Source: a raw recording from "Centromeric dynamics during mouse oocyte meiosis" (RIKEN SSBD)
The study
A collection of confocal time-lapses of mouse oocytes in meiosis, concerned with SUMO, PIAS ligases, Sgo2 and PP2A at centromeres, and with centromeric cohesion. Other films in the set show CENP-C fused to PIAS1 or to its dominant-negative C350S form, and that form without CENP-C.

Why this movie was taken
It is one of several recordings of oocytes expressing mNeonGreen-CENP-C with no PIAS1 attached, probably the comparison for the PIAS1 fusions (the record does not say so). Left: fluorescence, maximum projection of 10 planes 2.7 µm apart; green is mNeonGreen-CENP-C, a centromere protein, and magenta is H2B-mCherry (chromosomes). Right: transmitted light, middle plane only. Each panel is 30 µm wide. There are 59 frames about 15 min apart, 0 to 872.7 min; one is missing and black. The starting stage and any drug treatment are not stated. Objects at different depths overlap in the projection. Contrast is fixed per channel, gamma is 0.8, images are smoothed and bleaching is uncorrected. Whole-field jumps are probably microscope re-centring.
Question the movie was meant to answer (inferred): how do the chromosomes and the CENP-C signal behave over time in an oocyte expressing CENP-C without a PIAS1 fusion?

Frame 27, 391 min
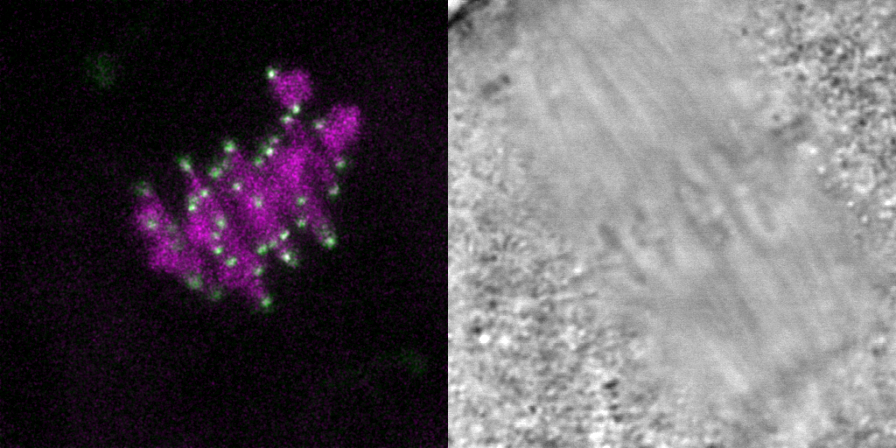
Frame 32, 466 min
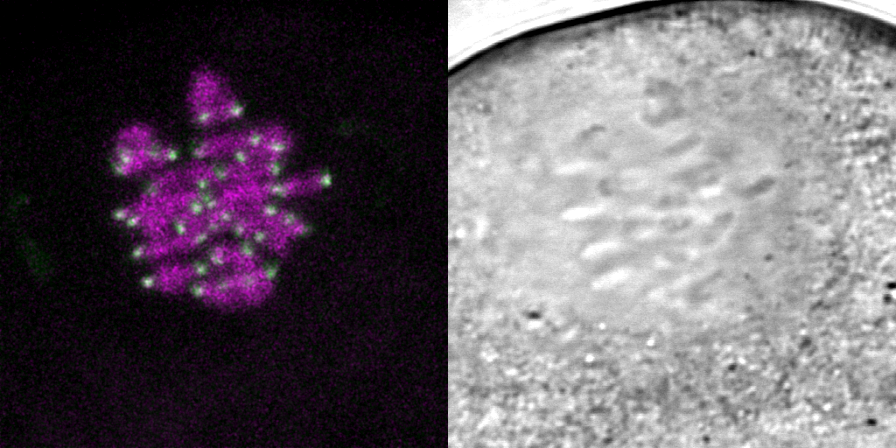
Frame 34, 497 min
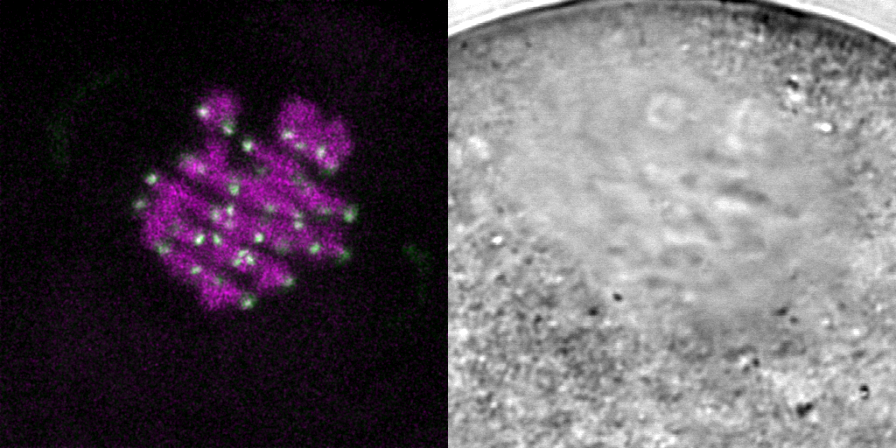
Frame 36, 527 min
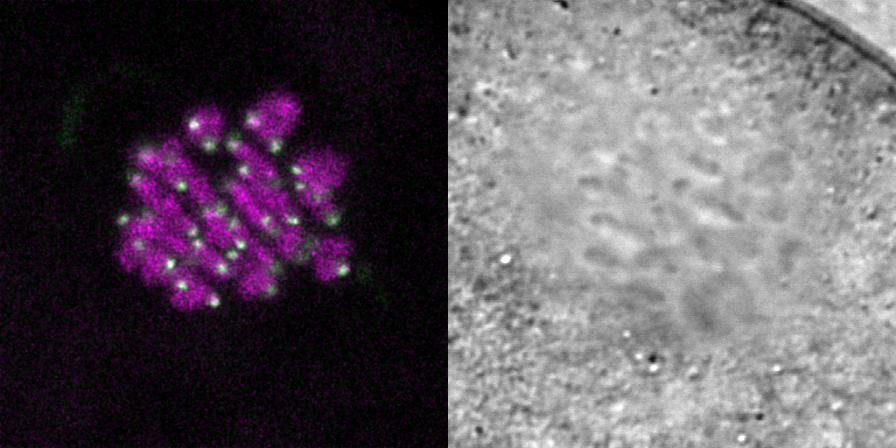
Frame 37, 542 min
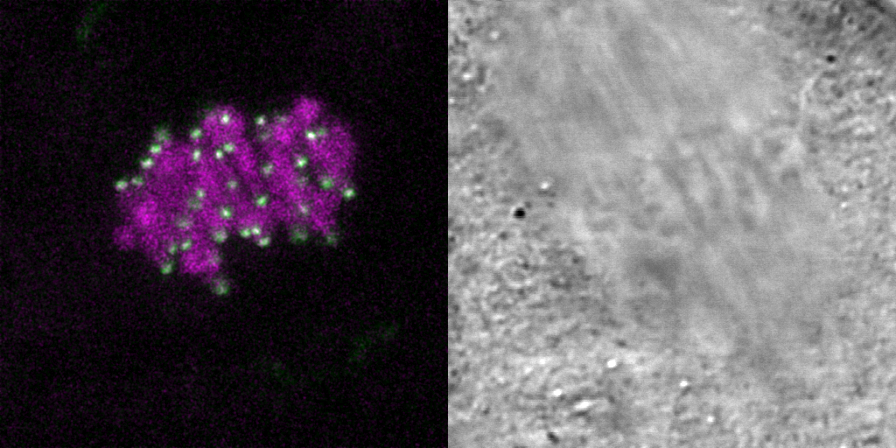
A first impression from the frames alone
Metaphase I persists for about 8 h after a plate first forms, with bivalents under tension and no anaphase I. Frames show a loose plate at 391 min, a tighter one at 421-436 min, and rods still carrying CENP-C at opposite ends at 873 min, with no separated homolog sets and no polar body in view. The notes record that a sister oocyte with the same fusion divided by about 8 h, so the carrier alone does not force arrest. Established: unstable or incorrect attachments can keep the spindle checkpoint active and block securin and cyclin B1 destruction. Inference: the repeated excursions of bivalents from the plate (617-677 min, 873 min) could be the attachment errors that sustain arrest. Dose of CENP-C, oocyte damage or a drug would look the same.

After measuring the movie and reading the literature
One egg stalls mid-division with chromosomes lined up
A mouse egg cell lined up its chromosome pairs and held them stretched across the spindle for about eight hours without splitting them; of four egg cells given the same label, this one and another stalled and two divided, and the films do not show why.

What this film cannot say comes first: no checkpoint, cyclin B1, securin or damage marker was imaged, and there is no unlabelled oocyte or dose scale. The cause of the stall is untested.

The stall itself is real. This oocyte lost its nuclear envelope between 15 and 30 min, had a plate by 391 min, and at 873 min was still one mass of rods with CENP-C at opposite ends. Its chromosome area never halved (107 to 147 µm², the rise probably reflecting brightening H2B), and 34-44 CENP-C spots remained, as expected for 20 unseparated bivalents with fused sister kinetochores. The same measure registers division in neighbours: L16 falls from 109 to 48 µm², and L7 from 106 µm² and 34 spots to 45 µm² and 24; L22 and L12 show separated sets. Maximum projection hides tilt and depth but cannot make separated sets look like end-labelled bivalents. Metaphase I therefore lasted at least 8 h after a plate, about 14 h after nuclear breakdown. Tension is inferred from stretched rods.

Two of four CENP-C oocytes stall (L15, L10) and two divide (L16, L7). The label does not force arrest; a partial effect is not excluded, since both opened oocytes with other fusions divided.

The proposed cause, attachment errors shown by excursions, is neither supported nor excluded. For it: L16 divided after three frames with only 3-4 kinetochore spots over 4.5 µm from the midplane, while L15 often had more (median 5, up to 11) and L10 had 4-8. Against it: 7 of 19 late L15 frames had only 4, and no division followed; L15's plate was as narrow at 421 min (8.0 µm) as L16's before division (8.2-9.1 µm). The count rises late in L15 (Spearman 0.68), which suits excursions being a consequence of long arrest. The literature is divided: a few misaligned bivalents are said not to delay division, while one delays it in half-sized oocytes.

The plainest account is sporadic arrest of a handled, imaged oocyte. In the nearest paper opened, PMC3898714, 84% of 63 controls extruded a polar body, at 9 h 22 min. Two or more failures in four would have a chance of 0.05 to 0.26 for base rates of 10 to 25%; the rate in this laboratory is unknown. DNA or light damage is a credible cause, as damage arrests meiosis I without reducing bivalent stretch.

The source paper was not found in ten searches, and the record gives no drug or outcome. What remains is a caution: this control condition includes oocytes that do not divide, so comparisons with PIAS1 fusions need counts.

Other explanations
1. Checkpoint held on by the attachment errors seen as excursions (first reader): about 12%. For: excursions persist in all 19 frames 41-59 at some level, and L16 divided only after three frames with 3-4 far-out spots; L10 also keeps 4-8 from frame 32. Against: 7 of 19 L15 frames are as tight by this count as L16 before division (4 spots), including two consecutive pairs (43-44, 46-47), and no division followed; the count rises late (Spearman 0.68), which suits a consequence of long arrest. Projection and tilt limit the comparison. Published work says a few misaligned bivalents do not stop division, but one delays it in half-volume oocytes. Test needed: Mad2 plus late Mps1 inhibitor; cannot be run.
2. DNA or light damage: about 15%, counted within the sporadic account. For: damage arrests meiosis I without loss of bivalent tension. Against: no marker; the same-date neighbour L16 divided.
3. CENP-C overdose: about 12%. For: 2 of 4 CENP-C oocytes stall, 0 of 2 others do. Against: 2 of 4 divide. Test needed: absolute dose and uninjected controls; cannot be run, as contrast is set per movie.
4. Undocumented drug: below 5%; same-date L16 divided and the record names none.
5. Artefact: below 2%. Maximum projection can hide bivalent orientation and tilt but cannot rejoin separated homolog sets; no averaging; black frames are too few in L15 (1) to hide a division.

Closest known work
Nearest opened: PMC3898714 (passages): control mouse oocytes 84% of 63 extrude polar bodies, 9 h 22 min ± 47 min; rare misaligned bivalents do not stop it. Same: injected, imaged oocytes with a non-dividing minority. Differs: Rec8-TEV strain, no CENP-C label, failures not described as aligned plates in the passages read.
PMC5665484 (passages): DNA damage arrests meiosis I through the checkpoint without loss of bivalent tension. Differs: etoposide, checkpoint measured.
PMC3220673 (passages): one bivalent keeps the checkpoint on. Differs: bisected oocytes, cyclin B1 measured.
PMC12214816 (passages): proTAME-treated mouse oocytes. Differs: drug added.
PMC8586017 (abstract only): metaphase I arrest on Cenp-V loss, with misalignment.
Left as new: only that 2 of 4 oocytes with this label stall; no new mechanism.

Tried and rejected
A first measurement printed nothing and was rerun. Plate width as a marker of excursions is confounded by spindle tilt (frames 31-36), so spot distances were used; tilt affects these too. Low-threshold spot counts pick up noise in L12 and L22 and were not used. My first wording, that L15's plate was as compact as L16's, was too broad: it holds for width and for 7 of 19 frames by spot count. Dose comparison dropped (contrast set per movie). Green fading not interpreted (bleaching uncorrected). Mask area rises with time in L15 (Spearman 0.91), read as brightening, not growth. L27 and L11 not opened (limit of five).

